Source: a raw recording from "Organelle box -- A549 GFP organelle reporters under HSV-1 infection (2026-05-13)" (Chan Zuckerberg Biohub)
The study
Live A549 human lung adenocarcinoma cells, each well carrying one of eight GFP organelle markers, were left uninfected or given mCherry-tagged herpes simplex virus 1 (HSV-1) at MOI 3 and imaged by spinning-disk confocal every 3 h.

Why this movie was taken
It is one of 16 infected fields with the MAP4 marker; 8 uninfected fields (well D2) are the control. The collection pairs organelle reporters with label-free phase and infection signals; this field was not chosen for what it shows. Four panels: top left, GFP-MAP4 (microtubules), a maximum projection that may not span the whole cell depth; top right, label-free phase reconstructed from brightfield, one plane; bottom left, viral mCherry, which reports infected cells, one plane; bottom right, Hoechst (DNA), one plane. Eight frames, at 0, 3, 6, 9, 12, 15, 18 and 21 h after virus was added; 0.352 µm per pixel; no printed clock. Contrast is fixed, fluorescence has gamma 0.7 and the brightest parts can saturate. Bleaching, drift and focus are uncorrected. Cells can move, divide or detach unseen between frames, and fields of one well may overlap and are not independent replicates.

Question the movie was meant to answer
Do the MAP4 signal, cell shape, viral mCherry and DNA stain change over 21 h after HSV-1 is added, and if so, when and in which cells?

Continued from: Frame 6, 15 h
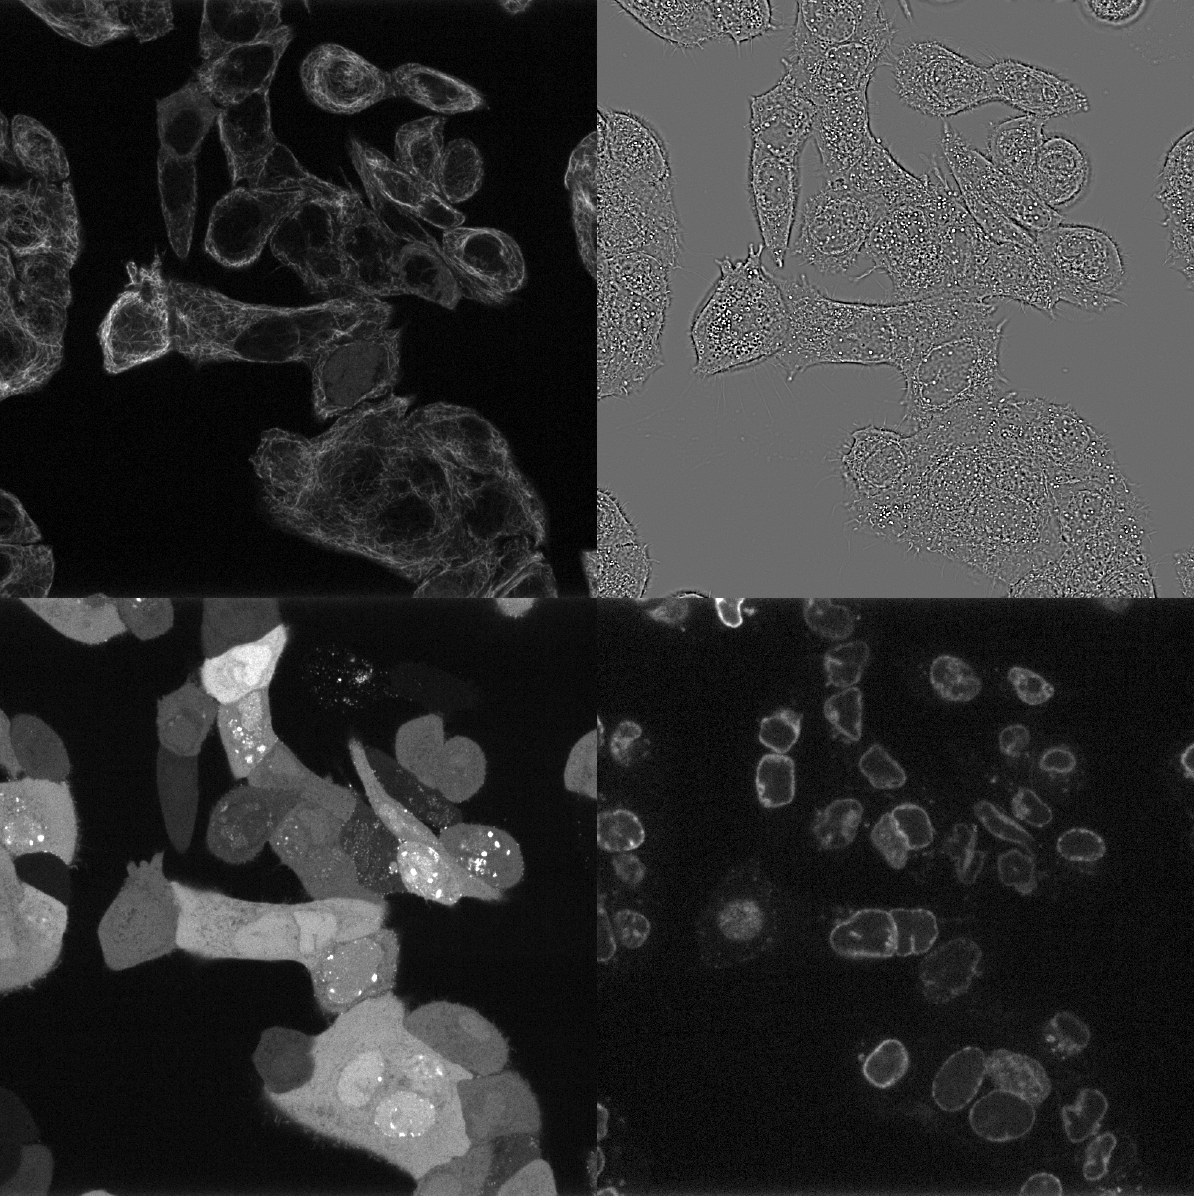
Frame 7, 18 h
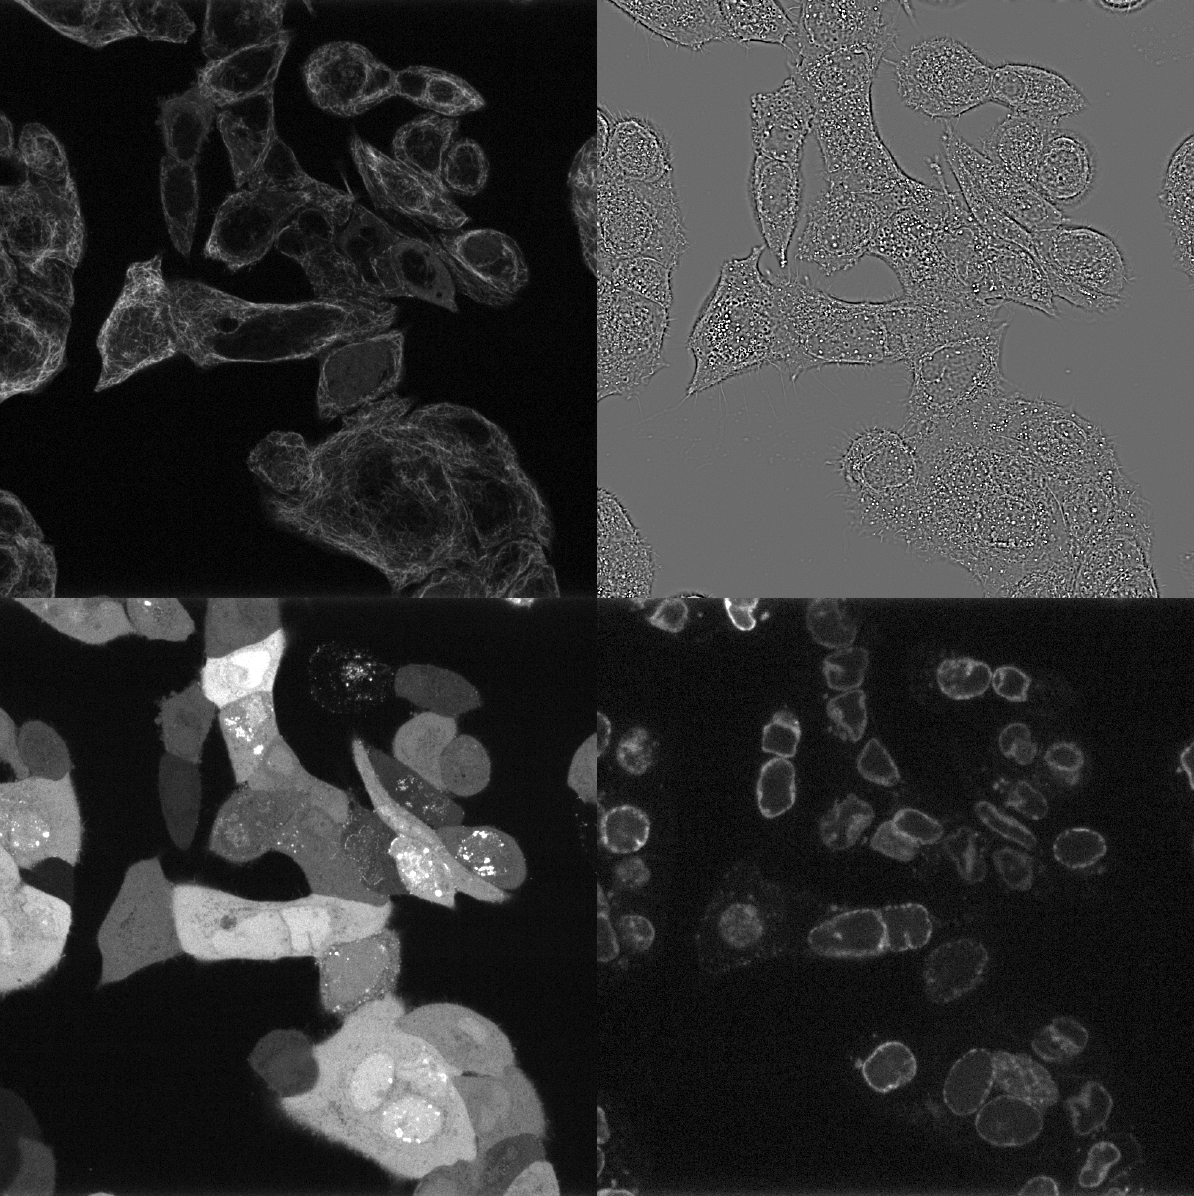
HSV-1 infection is still progressing cell by cell without widespread detachment. At the upper right, the elongated cell has switched from barely detectable to clear diffuse mCherry, and its chromatin moves to the nuclear rim. Chromatin also moves to the rim in its rounded neighbour, which gains puncta but still little haze. Both changes fit growing replication compartments, so chromatin displacement and strong diffuse expression are separable, although a focus shift could contribute.

The paired cells again differ in mCherry across a sharp border, so their match at 15 h was two levels crossing. In the central island, the rounded cell is catching up with its neighbour but remains about a fifth dimmer, so fusion is not shown.

Viral protein is also being redistributed. In the dim cell beside the first strong expresser, scattered puncta now trace the nuclear outline, while in the cell with nuclear MAP4 the large bodies give way to smaller puncta near the cell edge, perhaps outward transport or crowding by its swelling nucleus. MAP4 enters a second nucleus, in a body-bearing cell on the right, while filaments still surround it. MAP4 in the dim cell looks more diffuse. The granular cell has spread a new protrusion, keeping filaments and no DNA-rich rim despite its mCherry.

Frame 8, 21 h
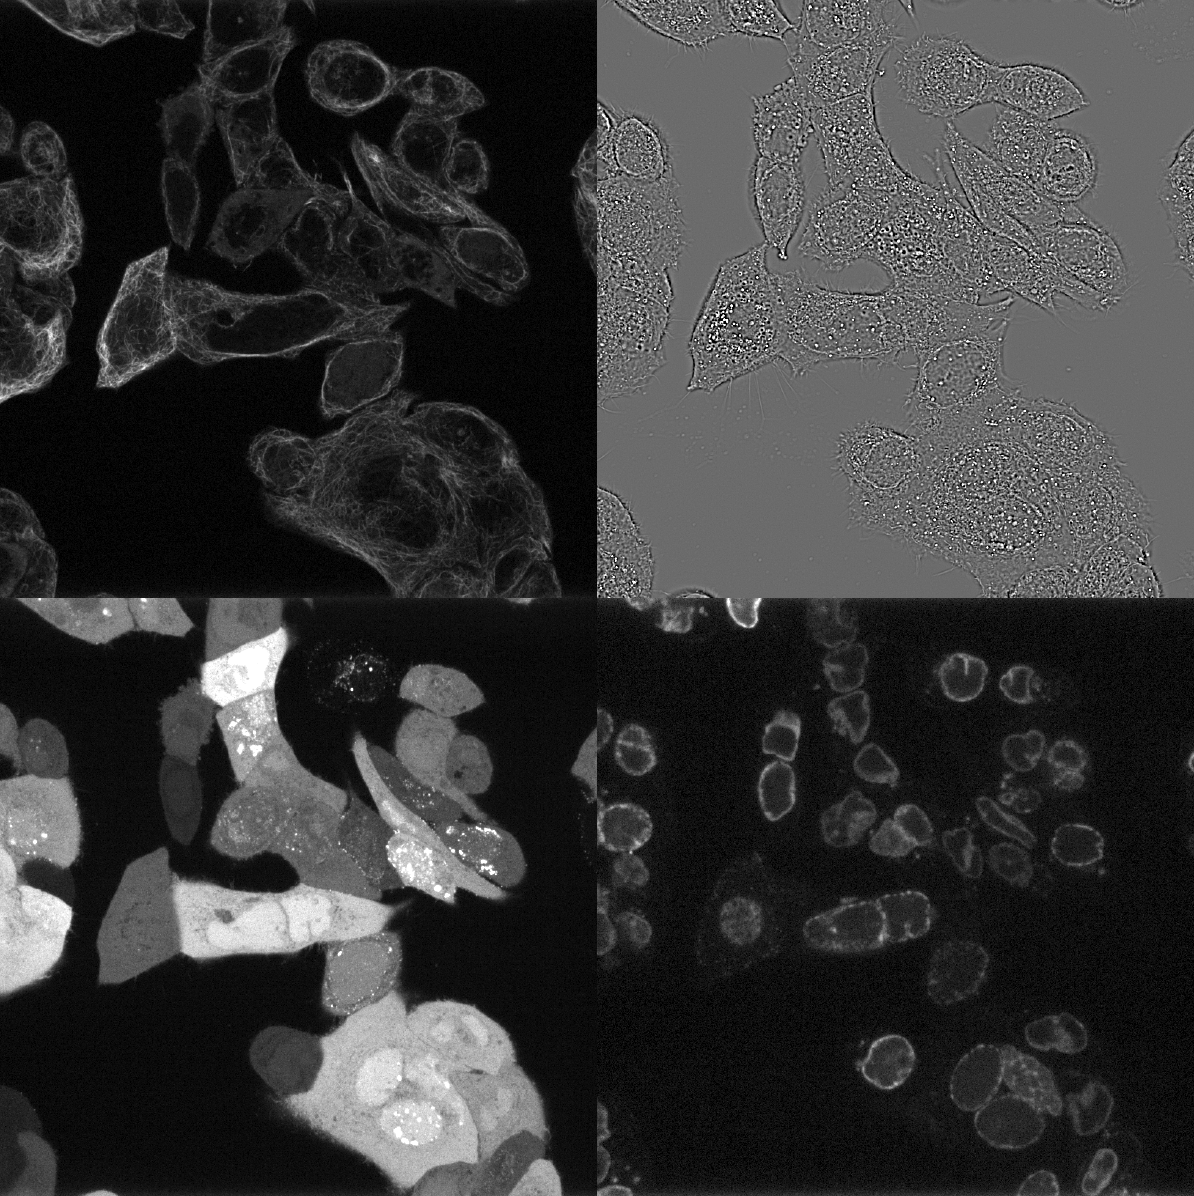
HSV-1 infection is now nearly universal in these cells, without widespread detachment. The lower syncytium may have absorbed its upper neighbour: their mCherry, about 1.5-fold apart at 18 h, now matches with no border. The neighbour was brightening steadily, however, and could simply have caught up, so a single frame cannot settle it. Another adjoining cell keeps a sharp boundary.

At the upper right, the elongated cell brightens nearly threefold and its nucleus is more indented, consistent with advancing infection. The round cell beside it still has puncta but almost no haze, while its nuclear rim sharpens further. Viral replication is probably under way there with little diffuse tagged protein.

Microtubule disorganisation spreads to the rounded central cell, whose cytoplasmic MAP4 is now smooth and bright between a dark nucleus and a sharp border; its neighbour keeps filaments, so the two are still separate despite their nearly equal mCherry. MAP4 remains inside the two nuclei it entered earlier. The nucleus below the second syncytium has swollen to about 400 µm², from about 270 µm² at 9 h; in other work HSV-1 also enlarges nuclei by 12-16 h (PMC6832731). The granular cell keeps filaments and textured chromatin despite mCherry. At 21 h expression is nearly universal, but microtubule collapse is not.

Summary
HSV-1 uses the host nucleus to express and copy its genome, while microtubules carry capsids and shape the cell. At 0 h, A549 cells form spread islands with filamentous MAP4 and mostly textured nuclei. By 3 h several cells have contracted, and two show faint mCherry. By 6 h contraction is at its steepest, about fifteen cells express mCherry at unequal levels, and several have DNA-rich nuclear rims. One lower outline encloses three nuclei, probably a syncytium; a second fusion is likely by 9 h, and the lower syncytium may absorb a neighbour by 21 h. By 12 h expression reaches nearly every cell. MAP4 then changes in two ways: from 9-12 h it turns smooth in the cytoplasm of a few cells, and from 12 h it fills the nucleus of others that keep surrounding filaments. Cell area does not recover overall, though single cells respread, and most stay attached, so infection advances without widespread cell loss.

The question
Largely answered. All four readouts change. Cell shape changes first: MAP4-covered area falls from 61% to 56% by 3 h and 44% by 6 h, then stays near that, and a second infected field also contracts. Three uninfected fields spread instead, to 85-98% by 21 h, so contraction belongs to the infected well and begins before most cells show mCherry. Diffuse mCherry covers about a third of cell area at 6 h, four fifths at 9 h and nearly all by 12-15 h; controls show none. Rimmed nuclei are common from 6 h and widespread by 12 h, although focus limits this reading. MAP4 reorganisation starts in one cell at 9 h and in more by 12-21 h, but most keep filaments. Mean MAP4 within cells halves here but falls only 10-20% in controls, so bleaching alone does not explain it; Hoechst also dims in controls, to about half, against a third here. One well of each kind and 3 h sampling limit cause and timing.

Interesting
1. Nuclei sharing one cytoplasm differ. In the lower syncytium two nuclei are hollow and the third stays textured through 21 h, yet all three are equally enriched in mCherry; a central cell also holds one rimmed and one textured nucleus. Replication may depend on genomes delivered to each nucleus, as genome number affects expression between cells in other work (PMC5161387), and nuclear mCherry does not report it. Confidence: moderate. Test: label viral DNA and ICP8 in syncytia.

2. MAP4 leaves its normal place by two routes. In some cells it becomes smooth in the cytoplasm around a dark nucleus, suggesting microtubule loss; in others it floods the nucleus while filaments remain, suggesting a leakier nuclear envelope. Both also occur in a second infected field. Neither tracks mCherry level: the brightest upper cell keeps filaments, while a dim left-hand cell loses them by 12 h. Confidence: high for the two patterns, low for their causes. Test: stain tubulin, endogenous MAP4 and nuclear pores, and add a free fluorescent protein too large to enter intact nuclei.

3. The round upper cell carries many puncta from 15 h with almost no haze, yet its chromatin moves to the rim by 18 h. It may have received virus from outside, with delayed expression, or be replicating with little diffuse tagged protein. Confidence: low. Test: identify the tagged protein, stain ICP4 and capsids, and block late entry with neutralising antibody, although direct cell-to-cell spread can resist it.

